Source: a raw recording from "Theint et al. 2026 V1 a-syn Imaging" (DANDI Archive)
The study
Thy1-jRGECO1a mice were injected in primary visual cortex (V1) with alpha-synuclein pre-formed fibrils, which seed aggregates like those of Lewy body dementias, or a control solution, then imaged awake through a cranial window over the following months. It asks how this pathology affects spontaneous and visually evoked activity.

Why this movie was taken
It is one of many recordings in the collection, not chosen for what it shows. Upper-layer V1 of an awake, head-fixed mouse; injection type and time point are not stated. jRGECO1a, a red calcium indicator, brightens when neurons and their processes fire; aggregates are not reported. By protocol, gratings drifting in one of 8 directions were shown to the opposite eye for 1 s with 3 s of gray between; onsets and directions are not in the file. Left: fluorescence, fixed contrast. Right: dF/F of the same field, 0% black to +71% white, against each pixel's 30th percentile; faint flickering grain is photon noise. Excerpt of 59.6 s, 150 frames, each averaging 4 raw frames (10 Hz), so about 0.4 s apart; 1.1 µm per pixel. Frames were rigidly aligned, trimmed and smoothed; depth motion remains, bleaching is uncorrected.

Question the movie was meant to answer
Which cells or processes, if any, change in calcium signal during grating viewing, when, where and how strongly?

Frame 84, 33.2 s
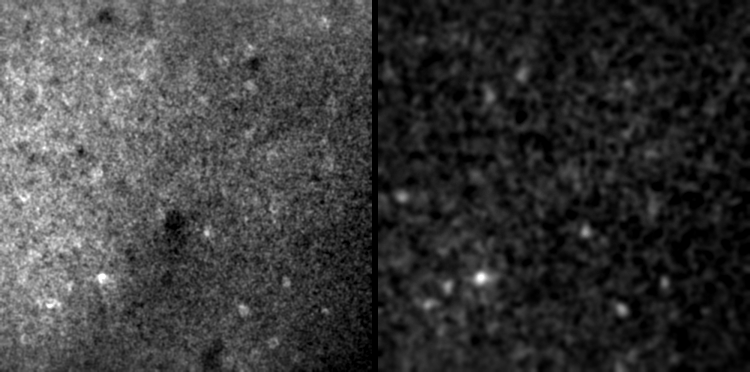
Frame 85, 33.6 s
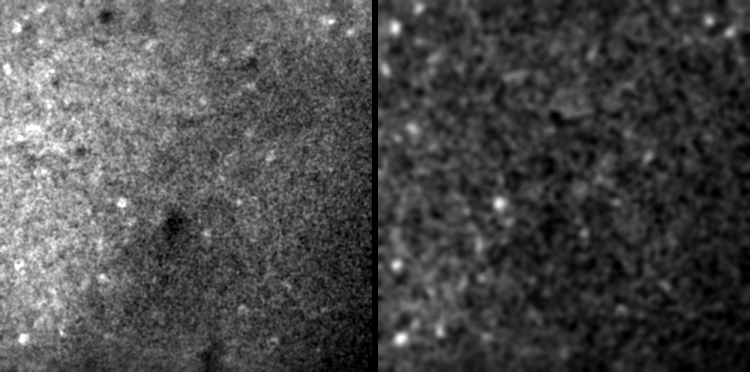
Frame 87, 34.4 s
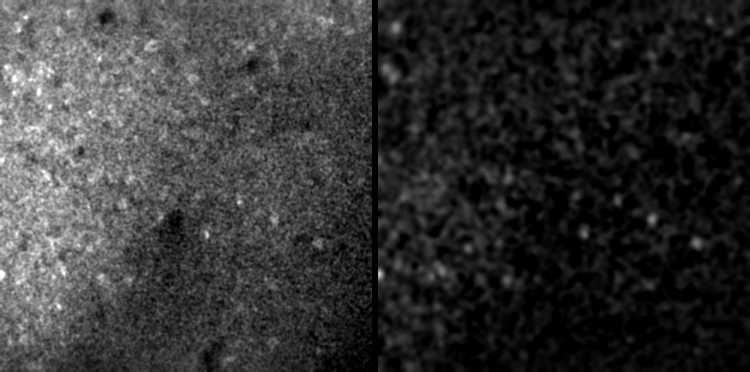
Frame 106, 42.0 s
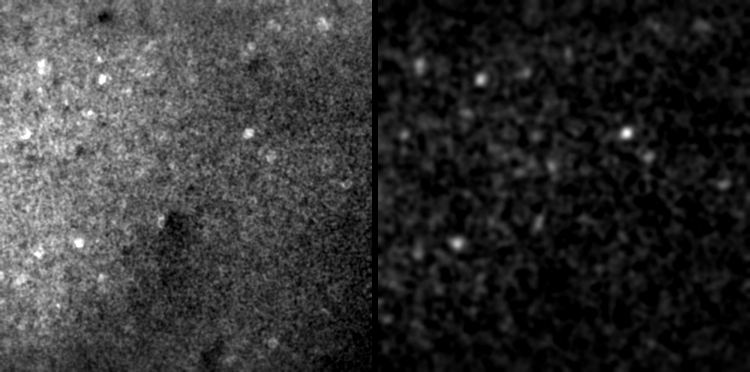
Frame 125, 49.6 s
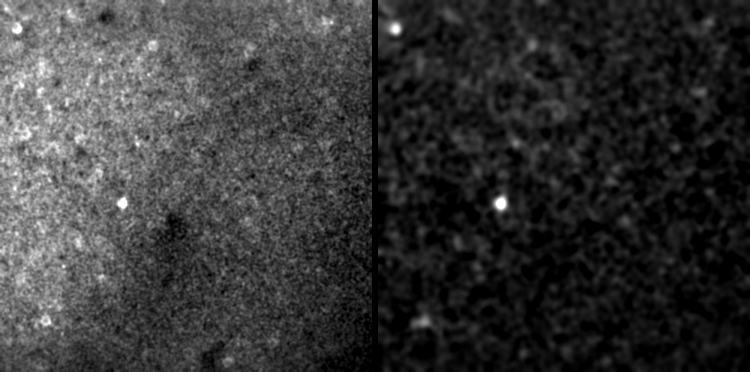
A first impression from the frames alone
Within one grating cycle the active set is handed over in 0.4 s, and the same handover appears again 16 s later. Frames: at 33.2 s one soma in the brighter tissue leads with weaker companions. At 33.6 s it drops while the gap-side soma and the bright edge cell take over. At 49.2 s what looks like the same early soma is raised among a scattered group, and at 49.6 s the same gap-side and edge cells dominate. Inference: each response may have an early and a late cell group, for example different latencies, an early set cut off by inhibition, or cells anticipating a predictable fixed-order sequence. A fixed grating order repeating every 16 or 32 s would make anticipation possible, but no onset is recorded. A sampling boundary between averaged frames, or chance firing before onset, could look the same. The early soma also fires at other phases (10.8, 26.8, 28.0 s), which weakens the idea.

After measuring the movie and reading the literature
Repeated cell switch follows the likely stimulus order
In mouse visual cortex, one neuron faded as others lit up twice 16 seconds apart, but the repeat is best explained by stripe patterns returning in a fixed order, while the fading neuron is a separate cell that may go quiet when patterns appear.

The decisive tests cannot be run: logged onsets and directions, raw 10 Hz traces and eye or running data are not available, and the cells were not matched elsewhere. What follows rests on one minute.

The reader saw one soma lead and others take over within 0.4 s, twice, 16 s apart. At 33.2-33.6 s this is real: the early soma falls from 0.54 to 0.24 as the gap-side soma jumps from -0.02 to 0.58. At 49.2-49.6 s the gap-side and upper edge cells jump again, but the early soma had peaked at 48.4 s and was fading, and the lower edge cell was silent. The gap-side soma's four large responses were clearly preceded by early-soma activity in only two.

The two sides follow different clocks. The field pulses every 4 s, as the protocol predicts. The gap-side soma is strong in 4 of 4 pulses spaced 16 s apart and in none of the other 11. Individually, 37 of 100 cells repeat at 16 or 32 s, where about 10 are expected; 63 do not. The repeat holds in another grating movie of this mouse (32 of 160 cells), fails in another mouse, and is not established in three spontaneous movies, although one of 42 tests there fell below 0.05. A repeating 8-step order is therefore likely for this mouse (about 90%), but is inferred.

The early soma has no such repeat (p=0.32 and 0.96). It falls at the pulse in 13 of 15 cycles, and in 8 of 9 when it was active beforehand. Against a real suppression: it was picked after the fact, two other cells score better on raw signal, and its drop beats its ordinary decay only at p=0.039. I put grating suppression at about 60% and claim it for this one cell. Its level does not predict the gap-side soma's grating (p=0.37), which gives no support for anticipation, though four cycles give little power.

Could processing have made this? Averaging four frames can sharpen a switch and hides order within 0.4 s, so latency groups below that are untested. Smoothing and a single plane mix nearby neuropil into somas; I used the fluorescence panel with and without subtraction. The excerpt shows 15 pulses, so each step at most twice. None of these would create a 16 s repeat; image shift and dark-gap contrast did not follow the pulse.

Nearest opened paper: PMC6181368, tuned responses in this mouse line with 110-180 ms half-decay, so no special inhibition is needed for the fade. What remains new is one possible suppressed cell, of a kind I know only from memory. The mechanism, and any link to alpha-synuclein, are untested. The source paper could not be read.

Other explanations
1) Early and late latency groups within one response (reader's idea): the early soma has no tuning repeat, precedes 2 of 4 gap-soma responses, and peaks in mid-gray (frames 12, 23, 28, 61-63, 70, 89, 99); about 3%. 2) Anticipation of a predictable order: order probably repeats, so it is possible, but early-soma level does not predict the gap soma's grating (p=0.37, only 4 such cycles, low power); about 5%. 3) Chance firing and ordinary decay of the early soma: drop exceeds non-onset decay only at p=0.039; about 35%. 4) Neuropil over-subtraction: makes most apparent 'down' cells (17 subtracted vs 1 raw); the early soma also falls raw. 5) Vessel-dilation shadowing (PMC7092962): drops of 0.3 or more in 0.4-0.8 s in one soma look too large and fast (inference, not tested). 6) Saccade- or arousal-linked cell (saccade-suppressed cells: PMC10506534): no eye or running data, untested. 7) Frame averaging: see report; can sharpen the switch.

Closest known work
Nearest, PMC6181368 (opened): Thy1-jRGECO1a mouse V1, 8 drifting directions, tuned responses, half-decay 110-180 ms. Same: mouse line, indicator, cortex, tuned cells; that decay lets a cell that stops firing fade in one or two frames here. Differs: it counts cells with increases; what is left as new is one possible grating-suppressed cell. PMC10849505 (opened): mouse V1, learned sequences, cells active ~300 ms after gray onset and cells ramping to the end of gray; differs in multi-day training, 0.8 s gray. PMC7092962 (opened): negative grating responses attributed to vessel shadowing. PMC10506534 (opened): saccade-enhanced and saccade-suppressed cells. PMC6971207 (opened): 8 directions with gray between, pseudo-random, layer 4, reduction over days. Recalled only: suppressed-by-contrast cells in mouse V1 (Niell and Stryker 2008; Allen survey); the ids tried from memory were not in the collection.

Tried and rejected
Population of suppressed cells: 17 cells with neuropil subtraction vs 1 raw at the first onset window; low-window test 12 of 100 subtracted vs 3 of 100 raw at p<0.01. The same low-window test in rec_16235809 gave 90 of 160 raw vs 6 of 160 subtracted because the whole field dims then, so it is uninformative there; the spontaneous movies gave 0-2 cells each. Tracing cells into rec_16235794: field correlation 0.317 but cells did not match. Field matching to rec_16235809, 811, 798: 0.12-0.15, no match. Early soma paired with the gap soma's grating: p=0.37. Ten searches found no readable paper on suppressed-by-contrast cells in mouse V1.

